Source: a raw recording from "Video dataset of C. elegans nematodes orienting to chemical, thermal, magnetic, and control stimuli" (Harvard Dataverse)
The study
The authors film groups of wild-type adult C. elegans in chemical, thermal, magnetic or control conditions and track animal centroids to compare migration behaviour.

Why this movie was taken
It is one of many assays in the collection, a control for the magnetic assays in which coils cancel the Earth's field in the arena. Nominally 20-30 wild-type (N2) day-1 adults are placed together in a droplet at the centre of a 10 cm square of agar; they can crawl away only once it is absorbed, at an unrecorded time. Single greyscale view, no fluorescent marker; worms are small bright curves that merge when clumped. Only the central ~36 mm is seen, about 56 µm/pixel (inferred). 360 frames, 5 s apart, about 30 min (inferred; no clock). Body undulations are not resolved, and worms may leave or re-enter the view. Assays were randomly rotated. Processing subtracts a blurred copy of each frame and dims static background, so long-stationary worms also dim and clumps get dark halos. Fixed marks are taken to be plate features, reflections or pen marks of unknown meaning.

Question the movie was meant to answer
With the magnetic field cancelled, whether, when and in which directions do worms move from the release point, and how are they distributed over time?

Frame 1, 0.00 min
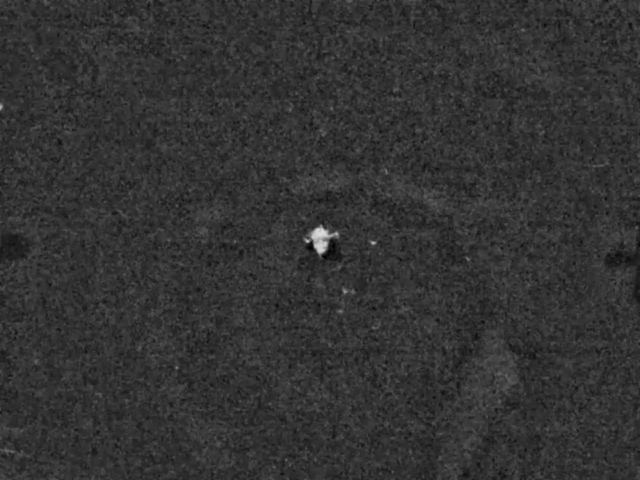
The animals are still held together at the release point, most likely by the liquid they were placed in. Nearly all the worm signal sits in one compact mass about 1.5 mm across, little more than one adult body length, with thin projections at its edges that are probably heads or tails of worms at the margin. Individuals cannot be counted within it, and a few faint specks nearby could be stray worms or plate marks.

Each day-1 adult is a roughly 1 mm crawler that moves by passing dorsoventral bends along its body-wall muscle, driven by motor neurons of the nerve cord. In a droplet, worms thrash, and surface tension traps them; on moist agar, a thin water film presses them to the surface and gives the grip for crawling. In other work, worms taken off food first search locally, with frequent reversals and sharp turns, then make longer runs over tens of minutes. Sensory neurons bias those turns when a gradient is present; AFD neurons have been proposed to sense magnetic fields, though this is disputed.

With the Earth's field cancelled, the assay asks whether dispersal lacks a shared heading. One frame shows only the starting point: no dispersal is evident yet.

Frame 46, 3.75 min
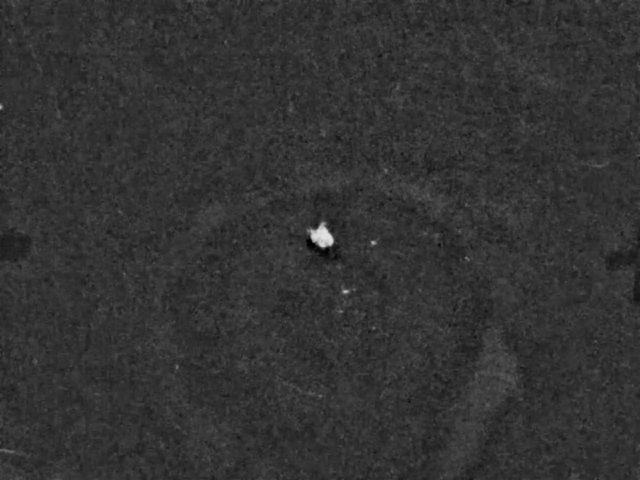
The worms are active but still held together, so the group has not begun to disperse. The mass stays at the release point while its outline and projections change from moment to moment, as expected if live animals are bending and pushing past one another rather than lying paralysed.

One worm, or a few entangled, briefly comes free. An arm stretches out by 0.33 min, its tip separates by about 0.5 min, and the free body lingers roughly 2 mm from the mass until 1.08 min. It drifts back by only about 0.03 mm/s over half a minute, far slower than the 0.1-0.3 mm/s at which adults crawl in other work, and an arm of the mass has reached it or taken it in by 1.17 min. Thrashing in residual liquid, or a poor grip on a wet surface, would explain such slow progress; a pause and reversal would look similar.

Most nearby specks keep their positions and brightness, which favours plate marks. One pair about 3 mm away changes: near 2.2 min one end fades while the other brightens, so it could be a nearly still worm changing posture. With no lasting departures, there is no heading to assess yet.

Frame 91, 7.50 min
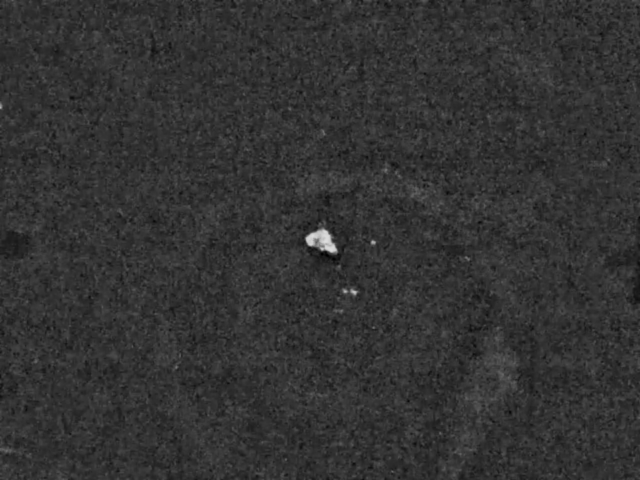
The worms remain alive and vigorous but still cannot leave the release point, so 7.5 minutes in there is still no dispersal. The group repeatedly loosens and tightens: it spreads into lobes at 4.33 min, branches into arms reaching to about 2 mm across at 6.25 min, is compact again by 6.83 min, and is a broader wedge now. The arms are probably heads, tails or several aligned bodies pushing outward, but none becomes a separate, lasting track.

That push-and-return fits residual liquid, whose surface tension would resist each body that stretches the droplet's edge. Social clumping is a weaker explanation, because in other work N2 carries a high-activity form of the neuropeptide receptor NPR-1 and tends to be solitary. The droplet itself is not visible, so this remains an inference.

The paired specks about 3 mm from the group are most likely one worm lying nearly still. At 7.08 min the faint end brightens abruptly with no other worm near, as a small change of posture would do, and the pair spans roughly half a millimetre like the bright parts of a single body. If so, at least one animal lay outside the group from the start, yet it has gone nowhere. The changing arms show no consistent heading.

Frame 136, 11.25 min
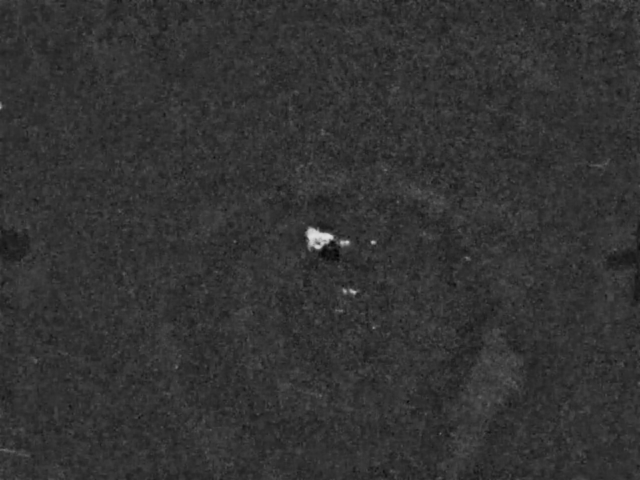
Single worms now leave the group and come back, so crawling has begun before dispersal has. From a thinning strand, one body comes free by 9.50 min and moves off at about 0.15 mm/s, reaching nearly 3 mm from the group's centre at 9.83 min. It then curves back and is no longer separate by 10.00 min. A second body sits just beyond the strand's tip at 9.92-10.08 min and rejoins in its turn. The group gathers by 10.67 min, and another small body now lies just off one side.

Moving off at crawling speed and turning on its own path suggests the first worm already gripped the agar, so liquid alone did not bring it back. Reversals and turns of local search, or contact with its neighbours, fit that return better. Absorption and evaporation are probably thinning the liquid, but the regrouping suggests that some restraint or entanglement remains.

The group's centre stays within about 0.2 mm of where it began, so the animals are not shifting as a body. Arms point to different sides, and no shared heading emerges. The paired specks, probably one nearly still worm, have not moved off.

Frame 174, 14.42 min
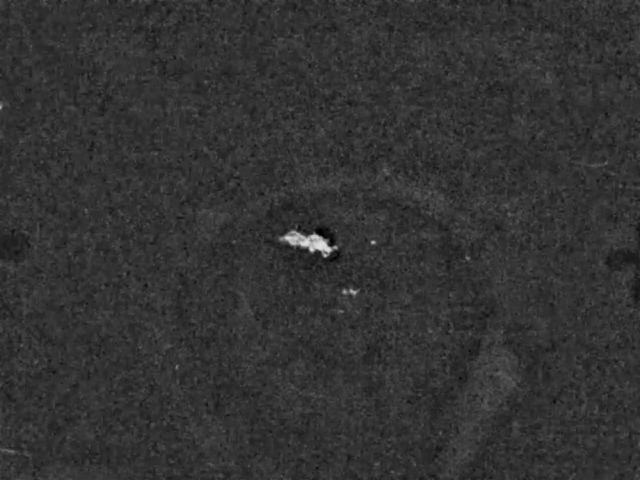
The first worm has escaped and made a sustained run, while the rest remain together. It breaks from the group's edge by 12.50 min, is roughly 5 mm away at 12.83 min and about 7 mm farther out by 13.33 min, travelling at about 0.24 mm/s. That is within known crawling speeds, so its body bends were gripping the agar. It backs up by about half a millimetre near 13.50 min, as in a short reversal, then runs on and is crossing the edge of the view at 13.92 min. Another small body circles close beside the group from 11.33 to 11.83 min and has rejoined it by 11.92 min.

One escape suggests the liquid has thinned enough at some edge for a worm to break free. The others draw together by 13.92 min, then stretch into a strand just over 3 mm long, so restraint by residual liquid, or entanglement, probably persists. One animal's direction cannot show a group heading.

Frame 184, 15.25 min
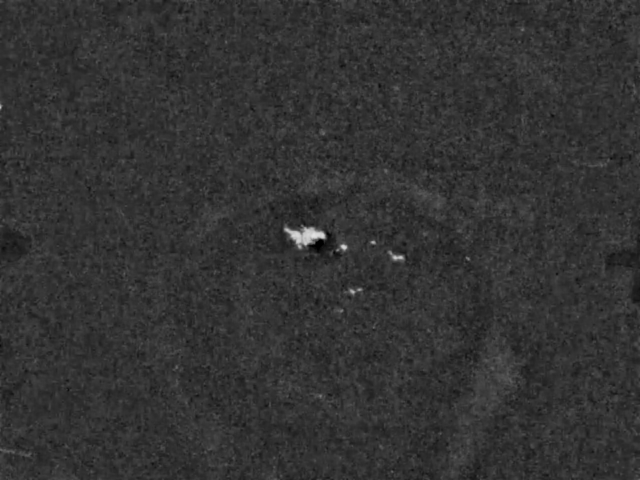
A second worm has very probably escaped, and another may be starting out behind it. The group first opens around a central gap at 14.58-14.67 min, then one side stretches into an arm by 14.83 min. By 15.00 min a body lies free just beyond that arm. It is farther out at each later time, covering about 2.5 mm in roughly 15 s. That is about 0.17 mm/s, within known crawling speeds, and it is now about 4 mm from the group's edge. Such steady progress suggests its body bends are gripping agar, with little pull back from the liquid.

Another small body now sits about 1 mm off the same side. It may be leaving too, but similar bodies earlier rejoined the group.

Using the same exit probably reflects a thinned or broken liquid edge there, rather than a shared heading; chance is also possible. The remaining worms contract again, so most are still held or entangled.

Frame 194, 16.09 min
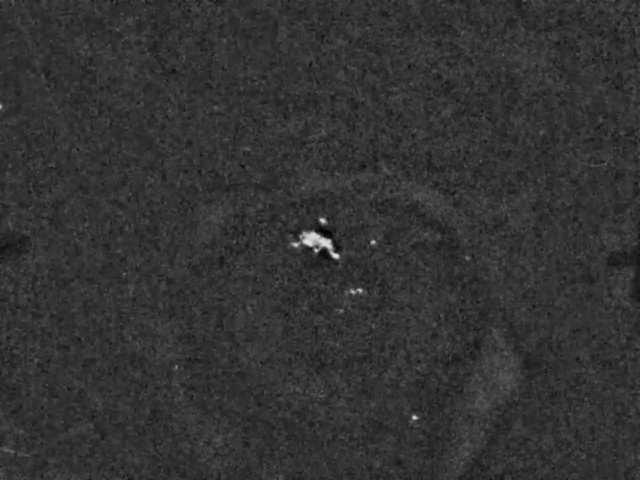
The second escapee has kept crawling, so its break from the group was lasting, while a third worm's departure has failed. The runner can be followed throughout: it covers nearly 7 mm over the first 35 s, about 0.2 mm/s, and is now about 11 mm from the group. Its path bends steadily one way, through more than 100 degrees, instead of holding one heading. In other work, a slight dorsal or ventral bias in body bends makes crawling worms curve without any gradient, which may explain this.

The small body that left behind it crawls about 2 mm out from the group's edge, swings back beneath the group at 15.67 min, heads in at about 0.2 mm/s and is against its margin by 15.84 min. Its full crawling speed, and a turn made well clear of the group, suggest it turned back on agar, so liquid alone did not hold it.

The nearly still worm 3 mm away slides about 0.4 mm along its own length between 15.00 and 15.33 min, before any other body reaches it, so it is alive and probably able to crawl. Most worms remain clumped. One body now lies under 1 mm off the opposite side, so exits are probably no longer limited to one edge.

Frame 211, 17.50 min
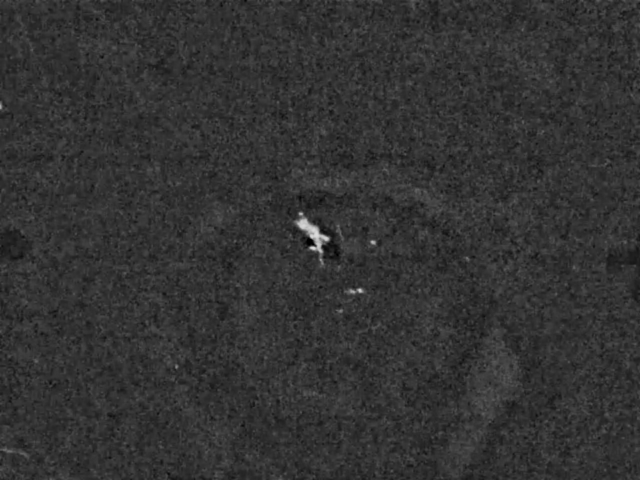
The second escapee sustains its run until it reaches the edge of the view, while most of the worms still hold together. From 16.09 to 17.25 min it covers about 15 mm at roughly 0.22 mm/s. Between 16.09 and 16.42 min it swings through nearly 180 degrees, in the opposite sense to its earlier curve, then runs fairly straight before bending again. A fixed dorsal or ventral bias therefore no longer explains its whole path. The swing is spread over about 20 s without a stop or slowing, so gradual steering fits it better than a reversal with a deep turn, though posture is not resolved.

The body beside the group at 16.09 min is soon no longer separate. Another lies about 2 mm away on a different side at 16.50-16.67 min, then passes close along the group and merges soon after 17.00 min. Returns by turning or re-entanglement are likely. The group branches, then forms a strand about 3 mm long, so its worms remain active. The faint thin line now beside it is probably a moving worm, because a brighter body lies in the same place in the seconds before.

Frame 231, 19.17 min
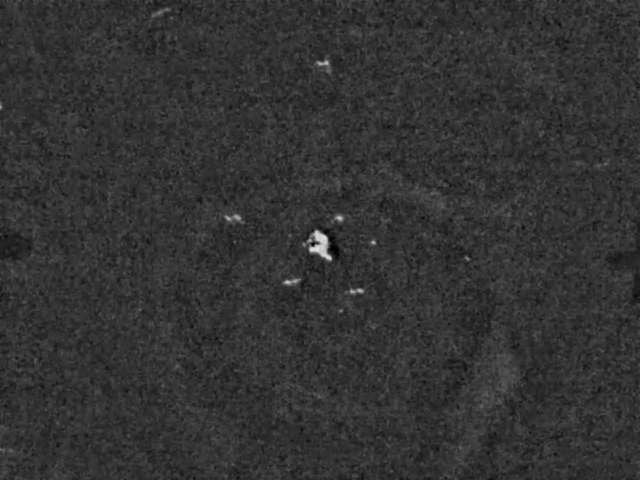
The group has moved from single escapes to repeated departures, so dispersal has properly begun, though most worms probably remain clumped. One worm breaks from the tip of the strand by 17.75 min and runs at about 0.2 mm/s, ending nearly 16 mm out near the edge of the view. Between 18.17 and 18.42 min it backs up by just over 1 mm, as in a reversal, then runs outward again. A second is now about 10 mm out, having sped up from roughly 0.08 to 0.17 mm/s. A third leaves at about 0.3 mm/s, gets about 7 mm away by 19.00 min, then doubles back and is now about 5 mm out.

Another worm circles instead of leaving. It comes out of the strand at about 17.75 min, loops round one side of the group as far as 4.5 mm from its centre, turns near 18.4 min and crawls back past the near edge to lie about 2.5 mm off now. Such a loop is what local search off food would produce. One more body lies about 2 mm off another side and could still rejoin.

Exits on several sides suggest liquid now restrains the worms little around the whole margin, leaving entanglement or individual timing to delay the rest. The two longest runs share a side, but too few animals have left to show a common heading.

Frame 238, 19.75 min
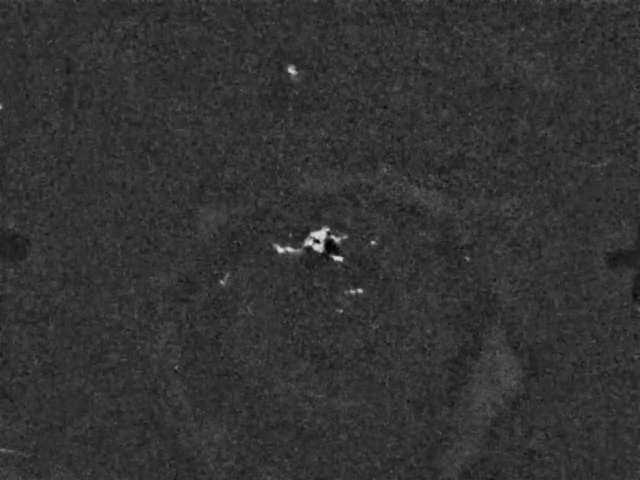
Dispersal continues, but it is a two-way exchange: worms leave while at least one comes back. The farthest runner reaches the edge of the view by 19.34 min and is then absent, so it probably crawled out. The body that was about 2.5 mm off the group keeps going along a curved path to about 5.5 mm, at roughly 0.13 mm/s, confirming a departure. The worm that had just changed course 5 mm away instead crawls back at nearly 0.3 mm/s. It probably passes beside the group by 19.50 min, then either merges or is confused with a neighbour that loops out and is back against the margin by 19.75 min.

Returning at full crawling speed from that far out suggests reorientation on agar, as in local search off food, not a pull by liquid. The worm 10 mm out also stalls, backtracks about 1 mm and ends only 2 mm from where it began, probably through a reversal and turn. An arm nearly 2 mm long now extends from the group, perhaps the next departure. Headings remain mixed.

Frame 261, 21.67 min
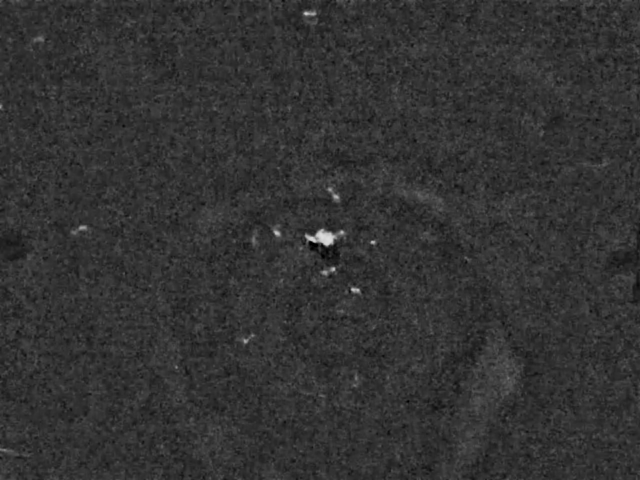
The worms are now dispersing as many individuals at once: about nine moving bodies, some faint, are separate from the clump, the most so far, and they surround it on several sides. The worm that was 5.5 mm out turns, pauses near 20.67-21.00 min, then runs on at 0.14-0.18 mm/s to nearly 14 mm. The stalled runner resumes outward to the edge of the view by 20.42 min. A body crawls in across the edge at 20.00 min, about 3.5 mm from where the farthest runner left half a minute earlier, so it may be that worm coming back; it then wanders 16 mm or more out.

A fresh departure makes the longest run: one worm is clear of the group at 20.42 min, travels outward at about 0.2 mm/s to about 12 mm by 21.17 min, then turns along the edge of the view. Another crawls over the nearly still worm at 21.08 min and continues outward to about 8 mm. The still worm shortens as it is touched but stays put, so contact changed its posture without sending it crawling.

Elsewhere one worm wanders back and forth, as in local search, and four bodies lie within about 4 mm and could still rejoin. The distant worms lie mostly in one half of the view, but numbers are small and paths turn often, so no shared heading is established.

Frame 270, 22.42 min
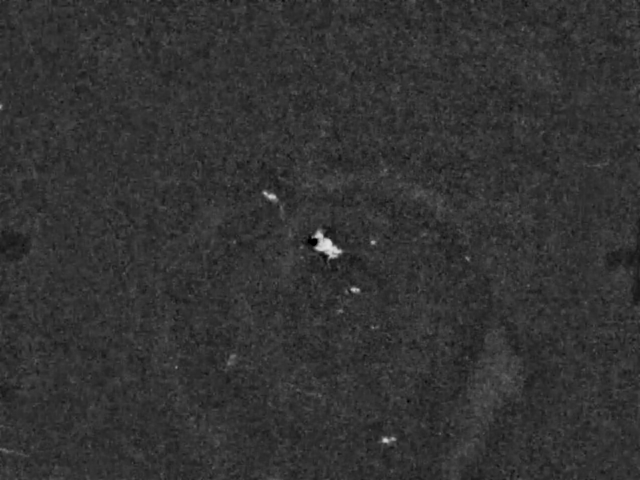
The worms are still dispersing, but local returns and exits from the view cut the separate moving bodies to about four, so this drop does not mean they have stopped crawling. Of those near the group, one crawls in from almost 3 mm away and is merged by about 22.00 min. Two or three others circle within about 3 mm. By 22.17 min most are no longer separate and have probably rejoined, though their paths cross too closely to trace each one. One of these probably becomes the body now about 4 mm out, moving away at roughly 0.2 mm/s, with a fainter second worm less than 1 mm behind it.

Farther out, three or four worms reach different parts of the view's edge and disappear, probably by crawling out; one first turns, then runs at about 0.24 mm/s. Another runs outward at roughly 0.12 mm/s, turns nearly at right angles after 22.17 min and is now almost 12 mm from the group. A further worm wanders back and forth before moving off.

Mixing loops, turns and long runs fits local search alongside dispersal, and the exits give no reliable shared heading.

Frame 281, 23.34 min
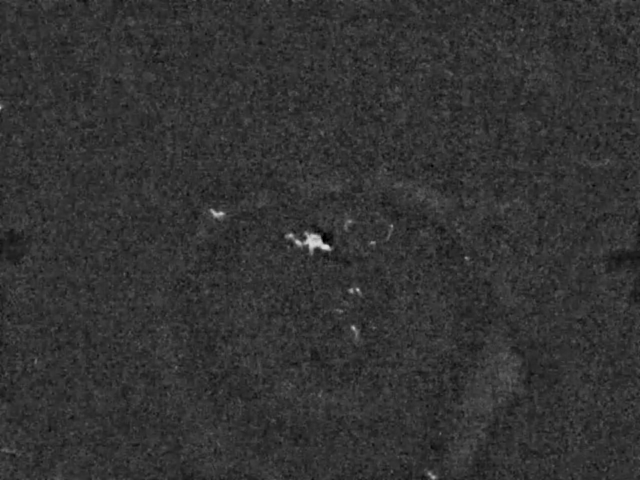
The worms still mix departures with returns, so crawling off has not become one-way dispersal. The outward runner near the group travels at roughly 0.2 mm/s until 22.75 min, then turns repeatedly and ends about 6 mm out with little further gain. A distant worm, about 8 mm away, instead sweeps a smooth arc at nearly 0.18 mm/s that bends back to within about 5.5 mm. Two others, 2-3 mm out, crawl back and merge by 23.17 min.

In other work, off-food search includes reversals, which depend on command interneurons such as AVA [PMC5965667, PMC6944407] and are often followed by deep turns; these could produce the returns. Sustained bend bias better fits the smooth arc.

The group stretches into a strand by 22.75 min, then sheds a body by 23.17 min; two now lie on that side. The farthest runner pauses from 22.84 to 23.17 min, then turns toward the edge. Headings stay mixed. The nearly still worm shows two separate bright parts again by about 22.92 min, soon after another worm passes within about 1 mm, so it is still changing posture without crawling away.

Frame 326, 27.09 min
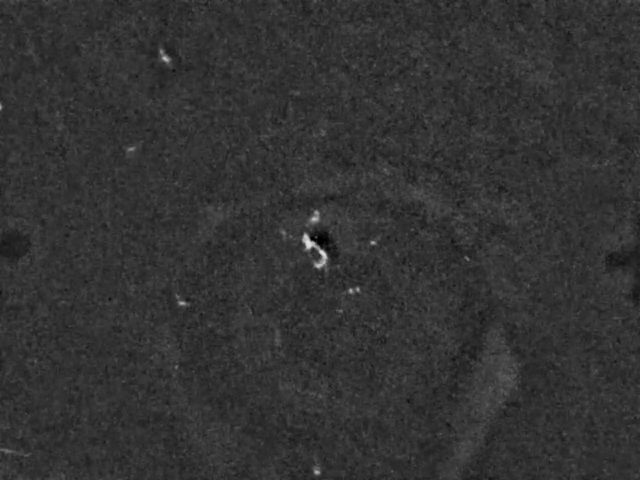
The worms continue to disperse, and the release group is probably shrinking. It stretches into a strand of nearly 3.5 mm by 24.50 min, loosens into pieces by 25.17 min and is now a thin hook about 2.6 mm long. Such a shape fits a few bodies lying end to end or alongside one another, so it is no longer safe to say that most worms remain clumped. Background subtraction can also thin a resting group, so the loss cannot be counted.

The worm that was about 6 mm out runs on at about 0.2 mm/s, slows and leaves the view by 24.83 min. The worm that had swept the smooth arc comes in close to the strand by 24.50 min but does not rejoin: it crawls past the tip, keeps going on the far side and is about 5 mm away by 25.00 min. Passing so near without stopping suggests that neither liquid nor contact captures every returning worm. It is probably one of two worms 6-8 mm out at 25.84 min, which are probably the pair now 12-14 mm out, their tracks bending. Another is about 8 mm away, and a body has crawled in across the edge since 26.25 min.

Three of the four distant bodies lie on one side, too few for a shared heading. The nearly still worm keeps its place even as another crawls across it at 24.67-25.00 min.

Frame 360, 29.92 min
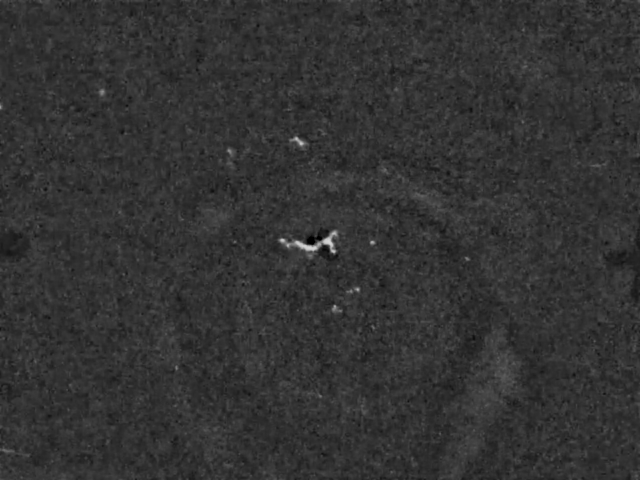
The worms disperse in their largest burst so far, yet a group still remains at the release point. At 28.00 min the group is reduced to thin fragments, with about eight separate bodies around it on nearly all sides. Their paths cross and bend more than they run straight out. One worm 5 mm away meets another crawling inward at about 28.33 min; one of the two then moves off beside a third worm, and this pair is 10-11 mm out at 29.00 min. Another, 4 mm out at 28.00 min, sweeps a wide arc at about 0.2 mm/s and is 11 mm away on a different side. Two bodies near the group at 29.00 min are curving back toward it after loops of about 4 mm, and one then heads out again.

By now only about four bodies are clearly separate, and the group is a branched strand about 3.3 mm long. Worms cover about a third less area at the release point over the last two minutes than at 14-16 min, so the shrinkage probably held, though dimming of resting bodies could add to it. Off-food turning and renewed contact or entanglement could both sustain this exchange.

Five of seven separate bodies lie toward one side at 29.42 min. Exits, returns and repeated sightings mean this cannot show a shared heading. Overall, worms left late, with lasting departures after about 12.5 min, by mixed runs and returns.

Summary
Day-1 adults crawl by passing dorsoventral bends along the body-wall muscle, but they need a thin water film on agar for grip. Until about 12.4 min the worms stayed active at the release point, repeatedly pushing out arms and regrouping. Residual liquid probably held them at first, although the droplet was never visible; by 9.50-9.92 min a worm could already crawl nearly 3 mm from the group's centre and return. The first lasting escape ran from 12.50 to 13.92 min and a second began at 15.00 min, both at roughly 0.2 mm/s. From 17.50 to 19.17 min departures became repeated and came from several sides, and by 21.67 min about nine bodies were separate. Dispersal stayed two-way: some worms ran out of view while others reversed, turned, circled and rejoined, as expected if local search off food mixes with longer runs. One animal, most likely a worm, lay about 3 mm away almost still throughout, shifting posture (7.08, 15.00-15.33, 21.08 min) but never leaving. The group thinned to fragments at 28.00 min, but was a branched strand of about 3.3 mm at 29.92 min, so many worms may have remained or returned.

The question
This movie answers it partly. Whether and when are fairly clear: worms make short sorties from about 9.5 min, leave for good from 12.50 min and often after 17.50 min, while a group persists at the release point through 29.92 min. Directions are skewed in this one assay: of 19 tracked outward crossings of a circle 7 mm from the release point, 16 fell in one half of it. These are not 16 independent choices, because worms re-cross, merge and may be counted twice. Two other control assays, one with the field cancelled and one with sham current, have skews of similar strength, not all toward the same side, so this one does not establish a shared heading. In other work single worms off food hold a course for tens of minutes with no external cue [PMC3818405]. Fixed marks give no compass direction, and one control assay cannot show what cancelling the field does.

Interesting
1. Worms return after crawling freely. One came back from about 7 mm at nearly 0.3 mm/s (19.00-19.50 min), while another passed close by the group without rejoining (24.50-25.00 min). This could be undirected local search or attraction to worm pheromones or moisture. The return is likely, its cause unknown. Compare tracked returns with simulated random walks, and test *daf-22* mutants, which lack most ascaroside pheromones; in other work they still make directed runs off food [PMC3818405], so returns can be scored separately.

2. The group persists after many worms escape, as it does in the same two other control assays, where the first worms leave within a few minutes. Residual liquid, entanglement or contact could maintain it; confidence is moderate, because dimming and merging prevent counts. Image the droplet directly, vary its volume, and compare N2 with aggregating *npr-1* mutants.

3. Runs combine smooth swings (16.09-16.42 and 22.42-23.34 min) with back-ups and abrupt turns (18.17-18.42 min, after 22.17 min). Bend bias or gradual steering, and reversal-linked turns, may both shape dispersal. The path shapes are fairly certain, the mechanism is not, because posture is unresolved. Film single worms at higher magnification and frame rate, then silence AVA to ask whether abrupt turns and returns fall while arcs persist.

